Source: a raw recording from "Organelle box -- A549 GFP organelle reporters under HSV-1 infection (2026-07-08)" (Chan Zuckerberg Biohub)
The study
Live human lung adenocarcinoma cells (A549), each well carrying one GFP-tagged organelle marker, were left uninfected or given mCherry-tagged herpes simplex virus 1 (HSV-1) at MOI 3 and filmed on a spinning-disk confocal.

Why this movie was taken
It is one of 32 infected fields (wells B4, C4) with the PEX3 marker; 18 uninfected fields (wells A4, D4) are the controls. The collection follows organelles, cell shape, nuclei and viral signal together. This field is from well B4 and was not chosen for what it shows. Top left: GFP-PEX3 (peroxisomes), a maximum projection that may not span the whole cell depth. Top right: label-free phase reconstructed from brightfield, one plane. Bottom left: viral mCherry, which marks infected cells by filling them, one plane. Bottom right: Hoechst (DNA), one plane. There are 7 frames, at 0, 3, 6, 9, 12, 15 and 18 h after virus was added; 0.351 µm per pixel. Cells can move, divide or detach unseen between frames. Contrast is fixed, with gamma 0.7 for fluorescence; the brightest parts can saturate. Bleaching, drift and focus are not corrected.

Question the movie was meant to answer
Do peroxisome signal, cell shape, nuclei and viral mCherry change over 18 h after virus is added, and if so when and in which cells?

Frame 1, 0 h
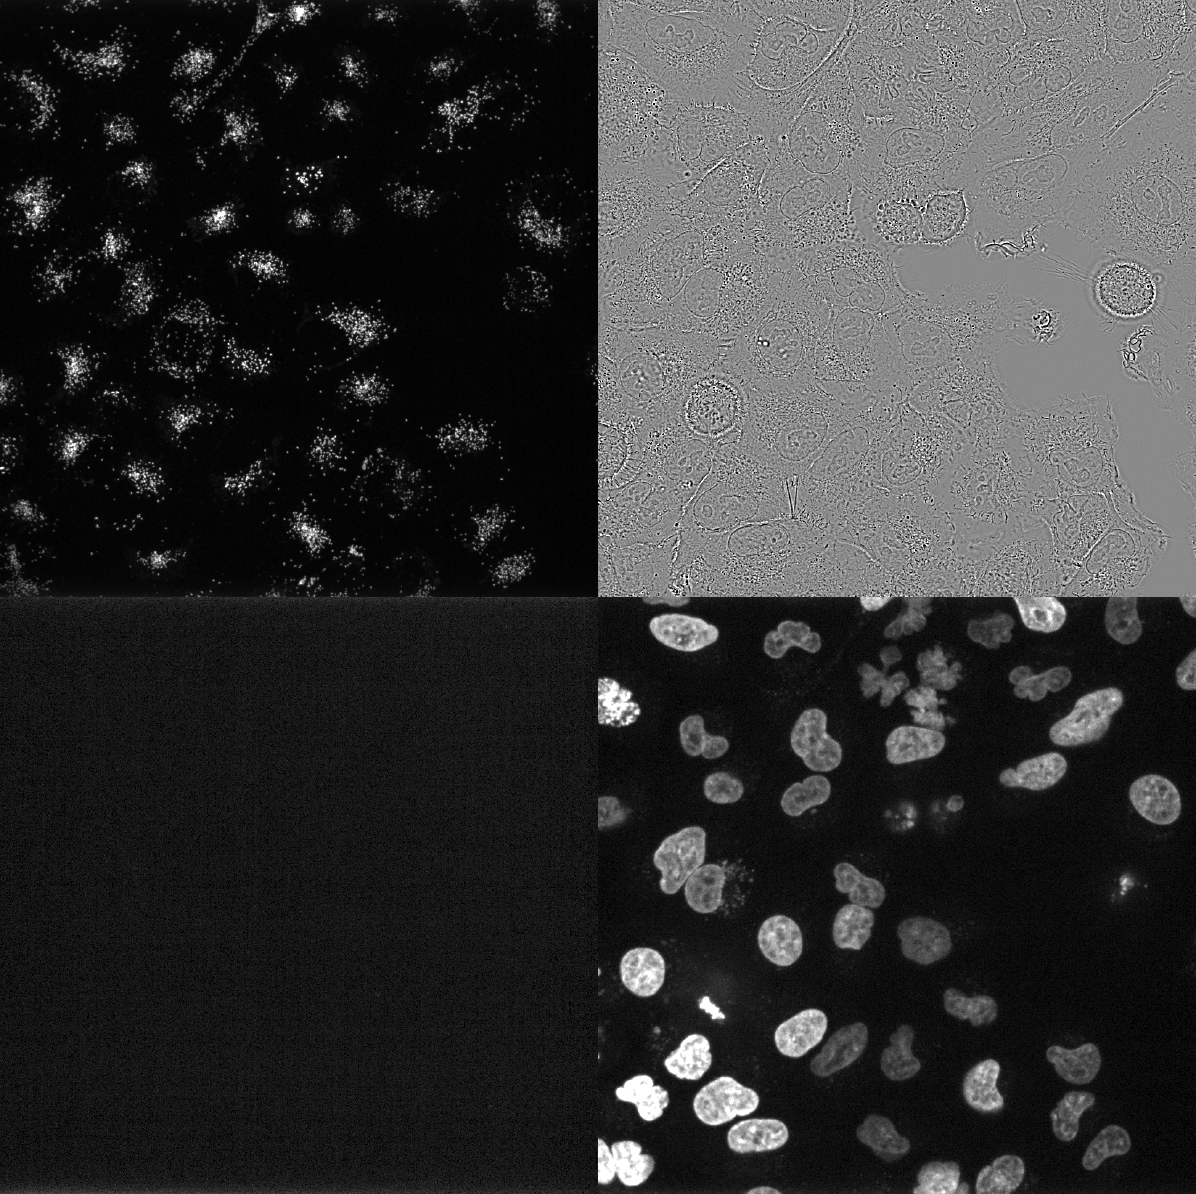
These A549 cells are a growing epithelial sheet, and each carries dozens of peroxisomes marked by GFP-PEX3, a membrane protein that helps insert other peroxisomal membrane proteins. Peroxisomes oxidise fatty acids, handle hydrogen peroxide, begin plasmalogen synthesis and host antiviral MAVS signalling. In other work, HSV-1 and the related cytomegalovirus increased peroxisome biogenesis [PMC9366835], probably to supply lipids for virion envelopes. HSV-1 capsids travel along microtubules to the nucleus, where viral genes are expressed in sequence and DNA is replicated, so the experiment asks how peroxisomes, nuclei and cell shape change as that program unfolds.

At virus addition, no cell shows mCherry above background. Virus may already be binding, but viral reporter has not accumulated. Peroxisomes are separate puncta, mostly crowded beside the nucleus with some scattered outward, as expected of organelles held along microtubules. Most cells are flat and spread, and part of the sheet borders an open gap. The population is cycling: one rounded cell holds a compact metaphase plate, and another, cut by the edge of the field, has clumped, probably prophase chromatin. A rounded pair and a lone rounded cell by the gap show only faint, patchy DNA in this plane, so division and death cannot be separated. Several nuclei are already deeply lobed, so lobing alone will not indicate infection later.

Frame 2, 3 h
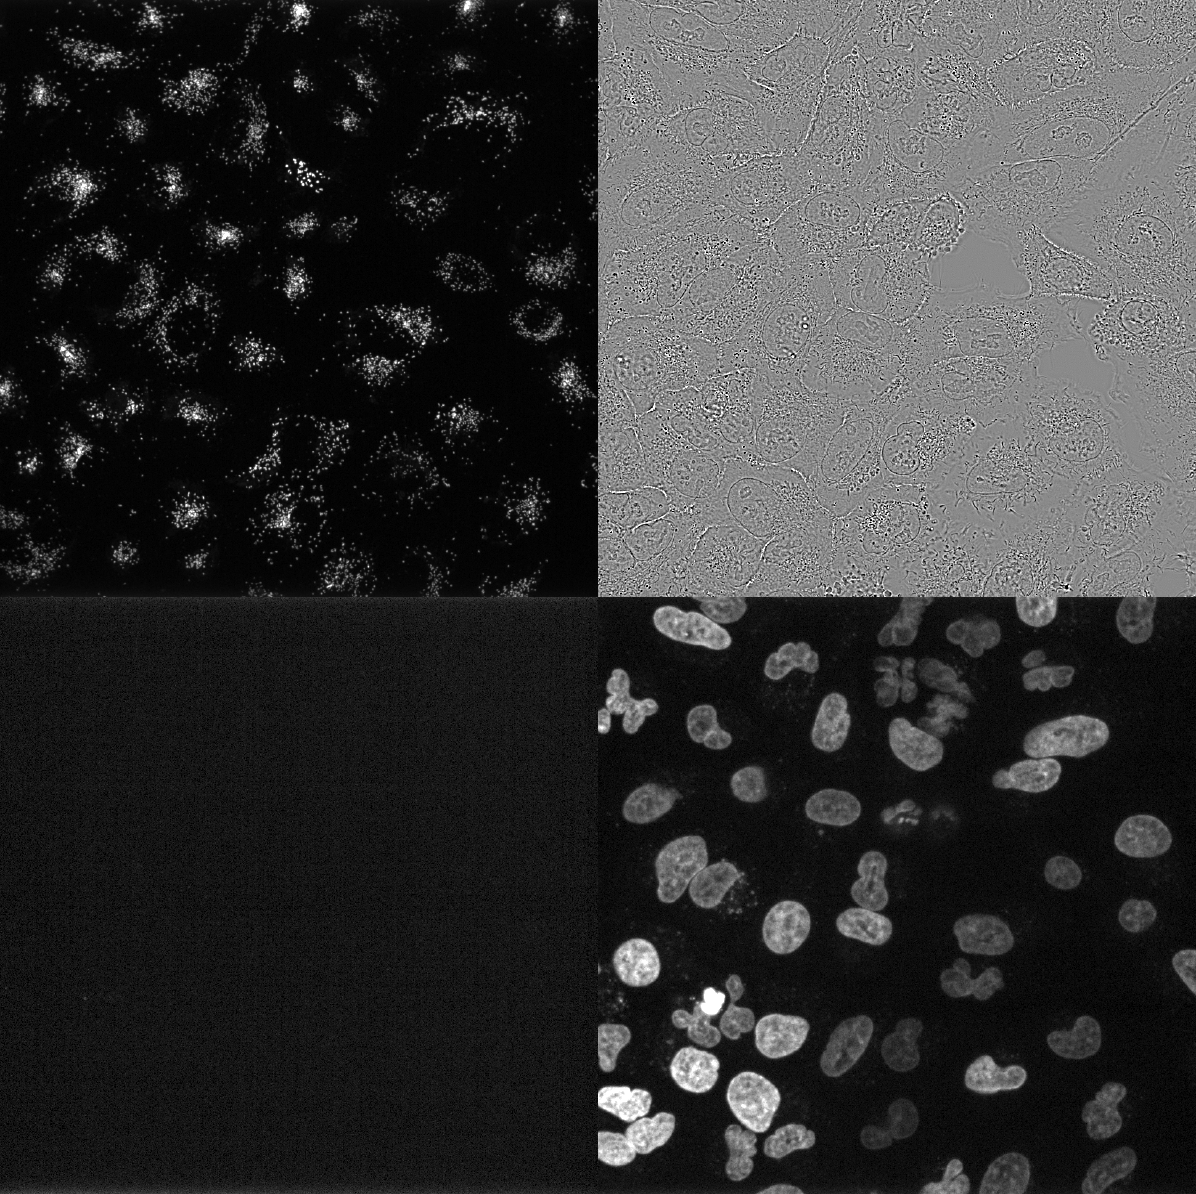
The sheet is still growing and moving, with no detectable viral reporter: mCherry stays at background in every cell. This does not rule out entry. In other work HSV-1 immediate-early transcription starts within a few hours, and fluorescent protein still needs time to accumulate and mature.

The lone rounded cell beside the gap has probably divided, which favours division over death in my earlier note. In its place are two cells with small, round, similarly sized nuclei, each ringed by peroxisomes, flattening into the gap as it narrows. The metaphase cell has also lost its rounded form. Two lobed nuclei now lie there, probably its daughters, although a very compact DNA body sits between them where the plate was, and could be a dying cell or chromatin that stayed condensed. Lobed nuclei also replace the clumped chromatin at the edge of the field, so some lobing may arise at mitotic exit.

Peroxisomes remain discrete puncta, mostly near nuclei, without a population-wide change. The rounded pair has partly flattened, but its patchy DNA remains unresolved.

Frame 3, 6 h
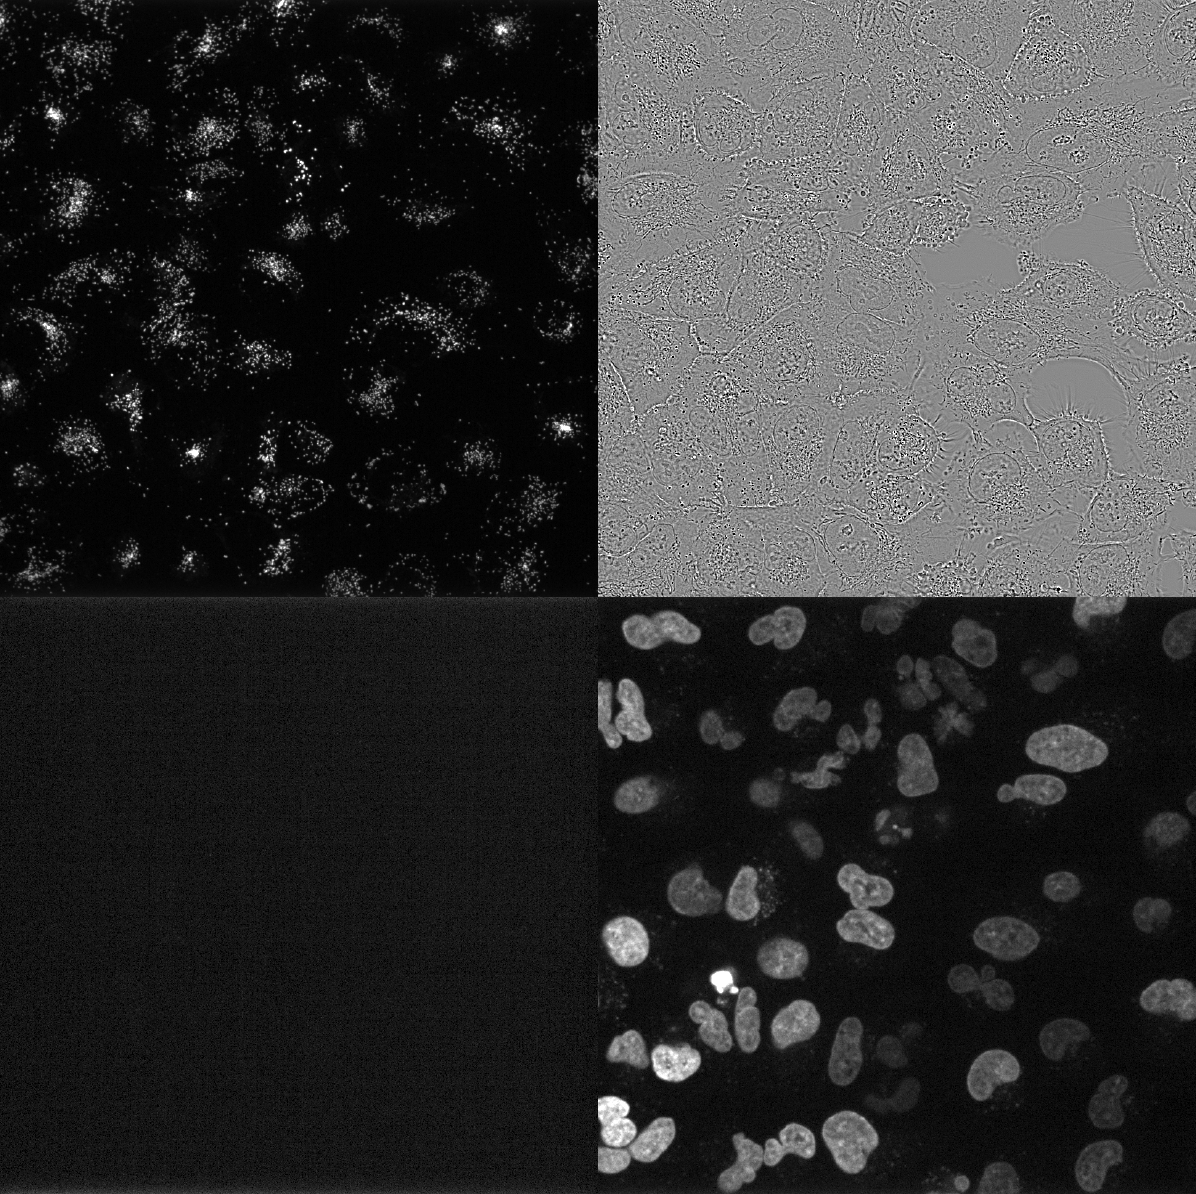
The cells still show no viral gene expression that this reporter can detect: at 6 h mCherry remains at background in every cell. Cell shape is nevertheless starting to change. Several cells have contracted, some with blebbed margins, in different parts of the sheet. Mitotic exit and ordinary motility could explain some of this, but early infection, before reporter has accumulated, is also possible.

Turnover continues. The two lobed nuclei from the probable metaphase division have become smoother and longer, as expected of nuclei reassembling in G1. The dense DNA body beside them stays compact and has small fragments nearby, so it is most likely a dying cell rather than a mitotic one. In the partly flattened pair, DNA now includes bright specks, either nuclear fragments or lobes of one nucleus cut by this single plane.

Cells bordering the gap are remodelling: one has fine fibres at its free edge, and another part of the gap has a smooth, concave margin. Closure has stalled, with the open area no smaller than at 3 h.

Peroxisomes remain discrete. Some cells' clusters look looser, and one cell's unusually large puncta have spread into a line, probably following its changing shape; tight clusters persist elsewhere.

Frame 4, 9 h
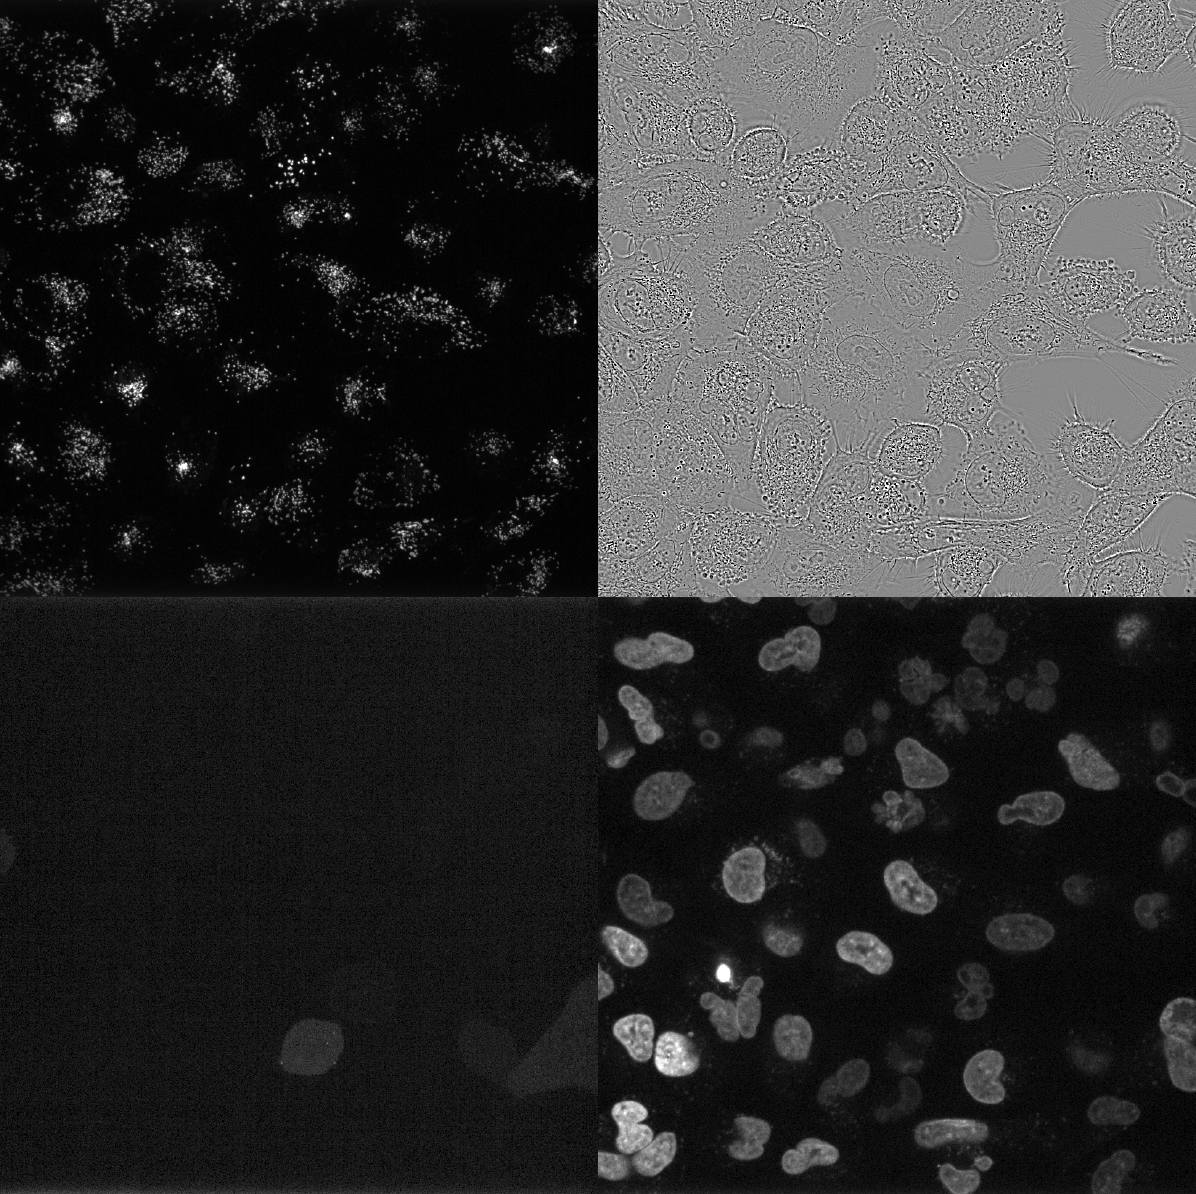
The viral program has reached detectable protein production in a minority of cells. mCherry now fills one compact, rounded cell in the lower sheet and, more weakly, a contracted cell beside the lower gap and its larger neighbour at the field edge, with another at the opposite edge. The flat cell beside the brightest one has a barely detectable trace. Staggered onset is expected even from one inoculum: in other work first expression varied between cells by more than 3 h [PMC5671993].

Nuclei may already be responding. In the positive cell at the field edge, one lobe has a DNA-poor interior inside a bright rim, where its nucleus was evenly stained at 6 h, and the lobes in the trace-positive flat cell have become ring-like. Early replication compartments would do this, though nuclear lobing contributes.

The sheet is also retracting, while uninfected fields stay closed or keep closing. Gaps have roughly doubled since 6 h, and bordering cells have pulled inward, leaving retraction fibres. HSV-1 represses integrin-adhesion genes in other work [PMC7925104], which fits. But several retracting cells lack mCherry, so they may be infected below detection or responding to neighbours.

Peroxisomes remain discrete, without a shared change in arrangement, but the field's PEX3 signal has begun to fall. In the former rounded pair, the specked DNA now looks like a many-lobed nucleus, arguing against fragmentation.

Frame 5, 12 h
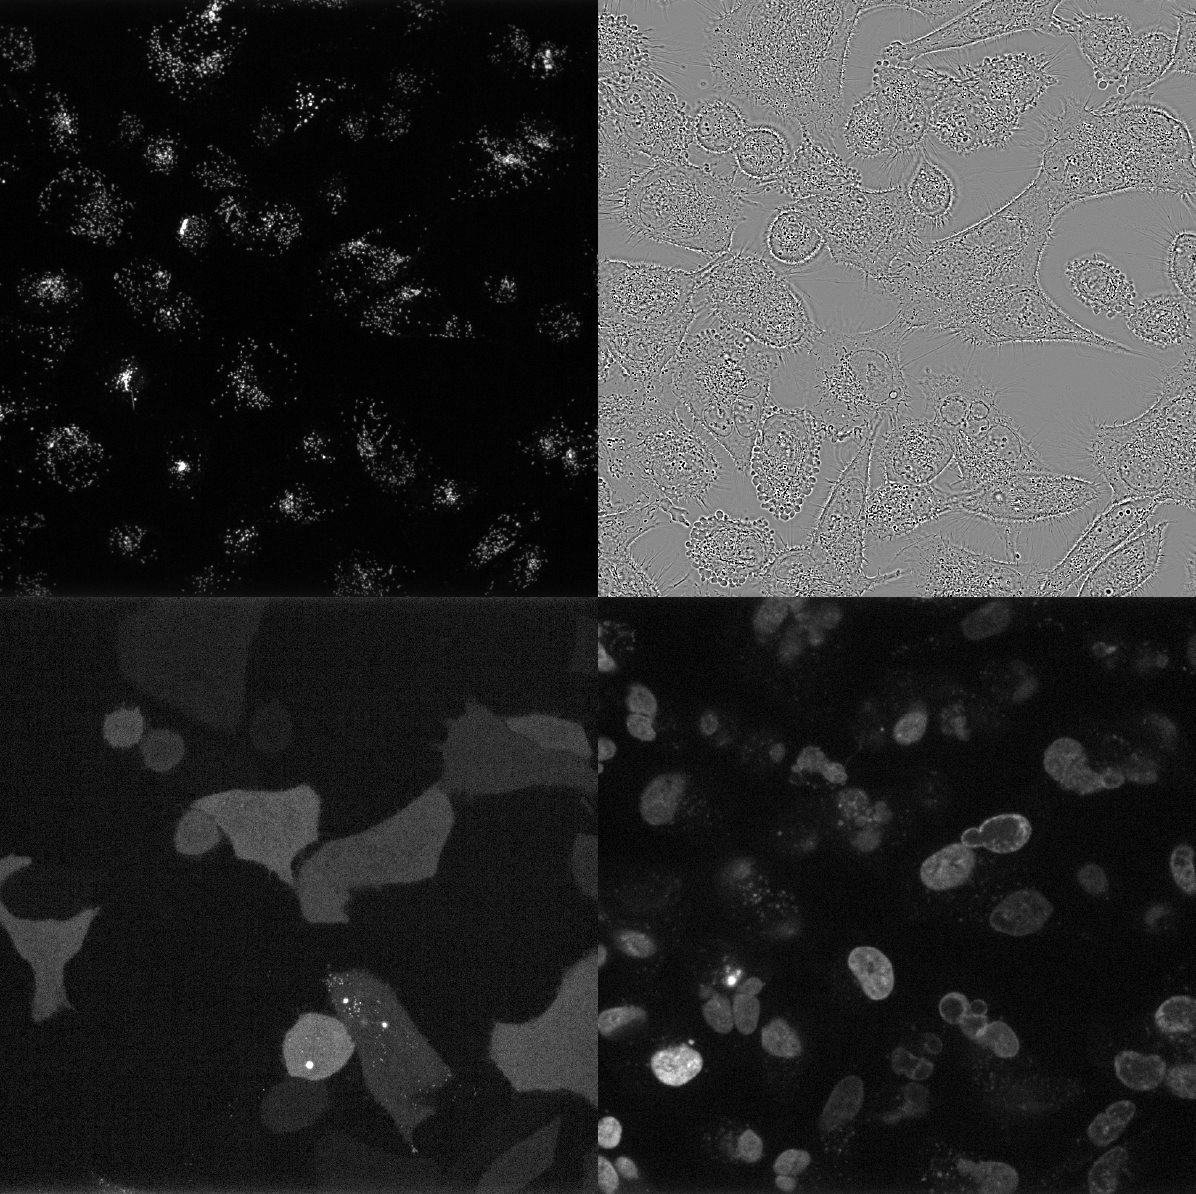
Viral protein production has spread from a few cells to about a third of the cell-covered area, with staggered intensities: the rounded cell that led at 9 h has brightened nearly fivefold, while a broad, flat cell is only now faintly positive. Two neighbours that were round but mCherry-negative at 9 h are now positive, so rounding preceded detectable reporter there. Yet several blebbing cells remain negative, so shape alone does not identify infection.

A positive cell body by the gap contains two touching nuclei. At 9 h the same two nuclei probably lay about 50 µm apart in what look like separate cells, and mCherry is now even across both, so fusion is more likely than earlier binucleation; overlap remains possible. Its budded nucleus has a DNA-rich rim and darker interior, as when HSV-1 replication compartments push chromatin outward [PMC6832731]. Rims around DNA-poor interiors also appear in other mCherry-positive cells, including one with bright lobe rings, which strengthens that reading.

Bright mCherry puncta in two adjacent positive cells are probably aggregates or lysosomal reporter. Gaps keep widening. Peroxisomes cluster in rounded cells, positive or negative, and stay dispersed in spread positive ones. Their total PEX3 signal is now little more than half its 3 h level, a fall not seen in uninfected fields; host shutoff or cells rising out of the imaged depth could cause it.

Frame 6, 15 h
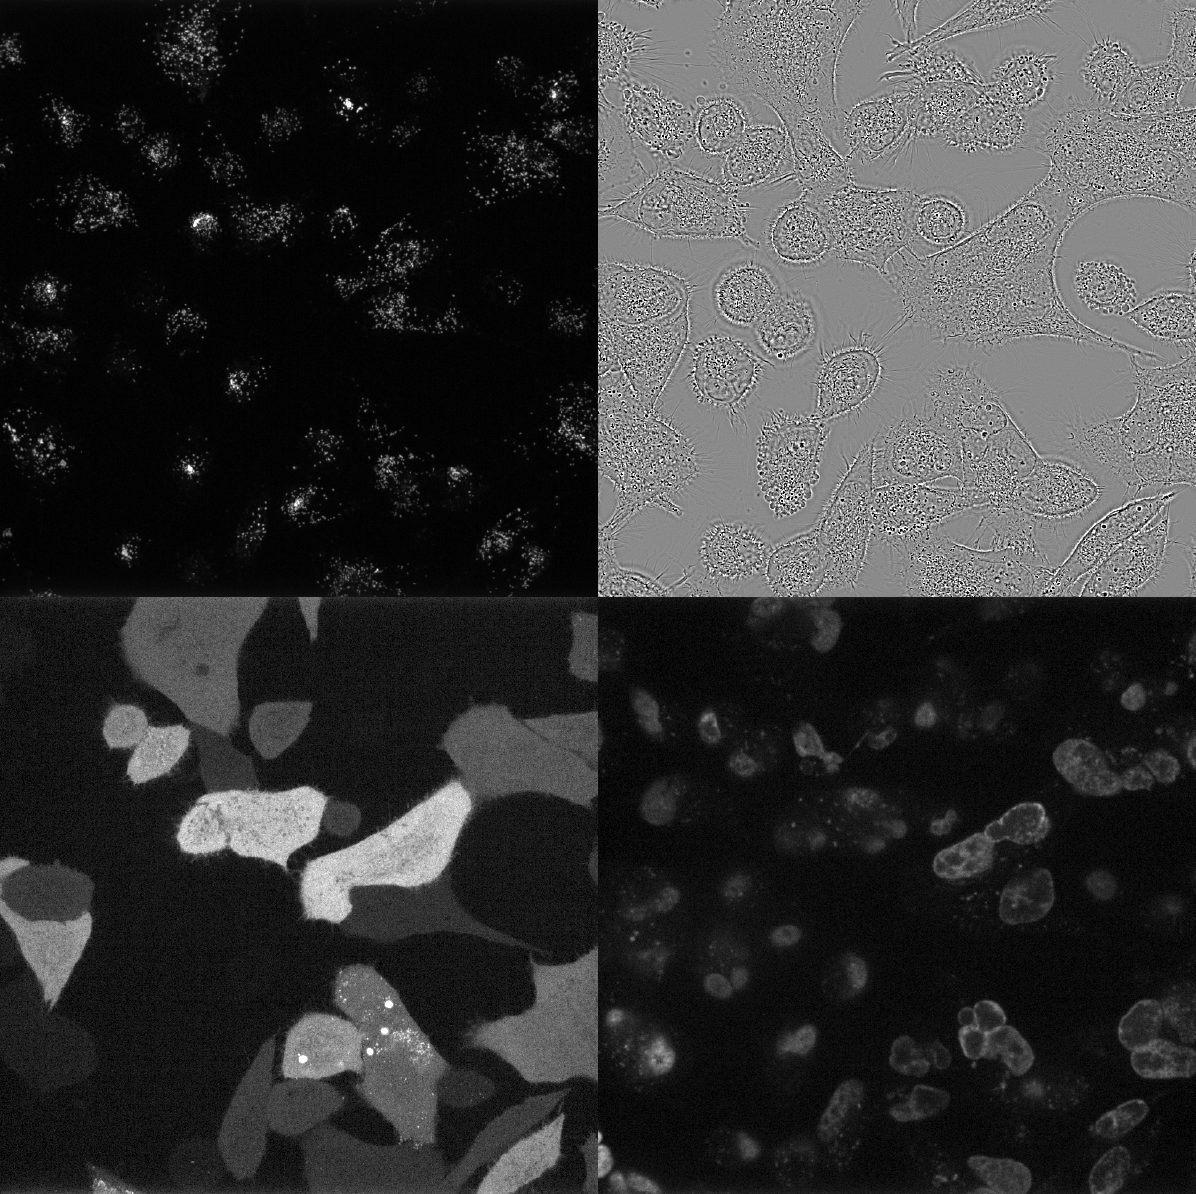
Viral protein production now accelerates, and reporter fills about half the field. The two central positive cells brighten about four- to fivefold and overtake the 9 h leader, whose mCherry rises by only about half as it partly respreads. Several formerly negative neighbours are faintly positive, through later onset of the first infection or possibly early spread.

Nuclear change now tracks infection better. In the brightest elongated cell, both nuclei have DNA-rich rims and dark interior patches, although one was fairly even at 12 h. This strengthens the replication-compartment reading, since HSV-1 compartments push host chromatin outward.

Cell shape separates from reporter: the brightest cells stay largely spread, while the left-central sheet breaks into rounded cells with no clear mCherry, trailing retraction fibres. One of them was flat at 12 h and now carries at most a trace. This weakens my 9 h link between rounding and reporter; those cells may be stressed bystanders, or infected but not yet expressing enough to detect.

Reporter puncta multiply beside one lobed nucleus, probably in lysosomes or aggregates. Peroxisomes remain discrete, scattered in spread bright cells and clustered in some rounded ones, including negatives, so cell shape probably dominates their arrangement. Their PEX3 signal keeps falling, including in a central positive cell whose area has barely changed, so rounding is not the whole cause.

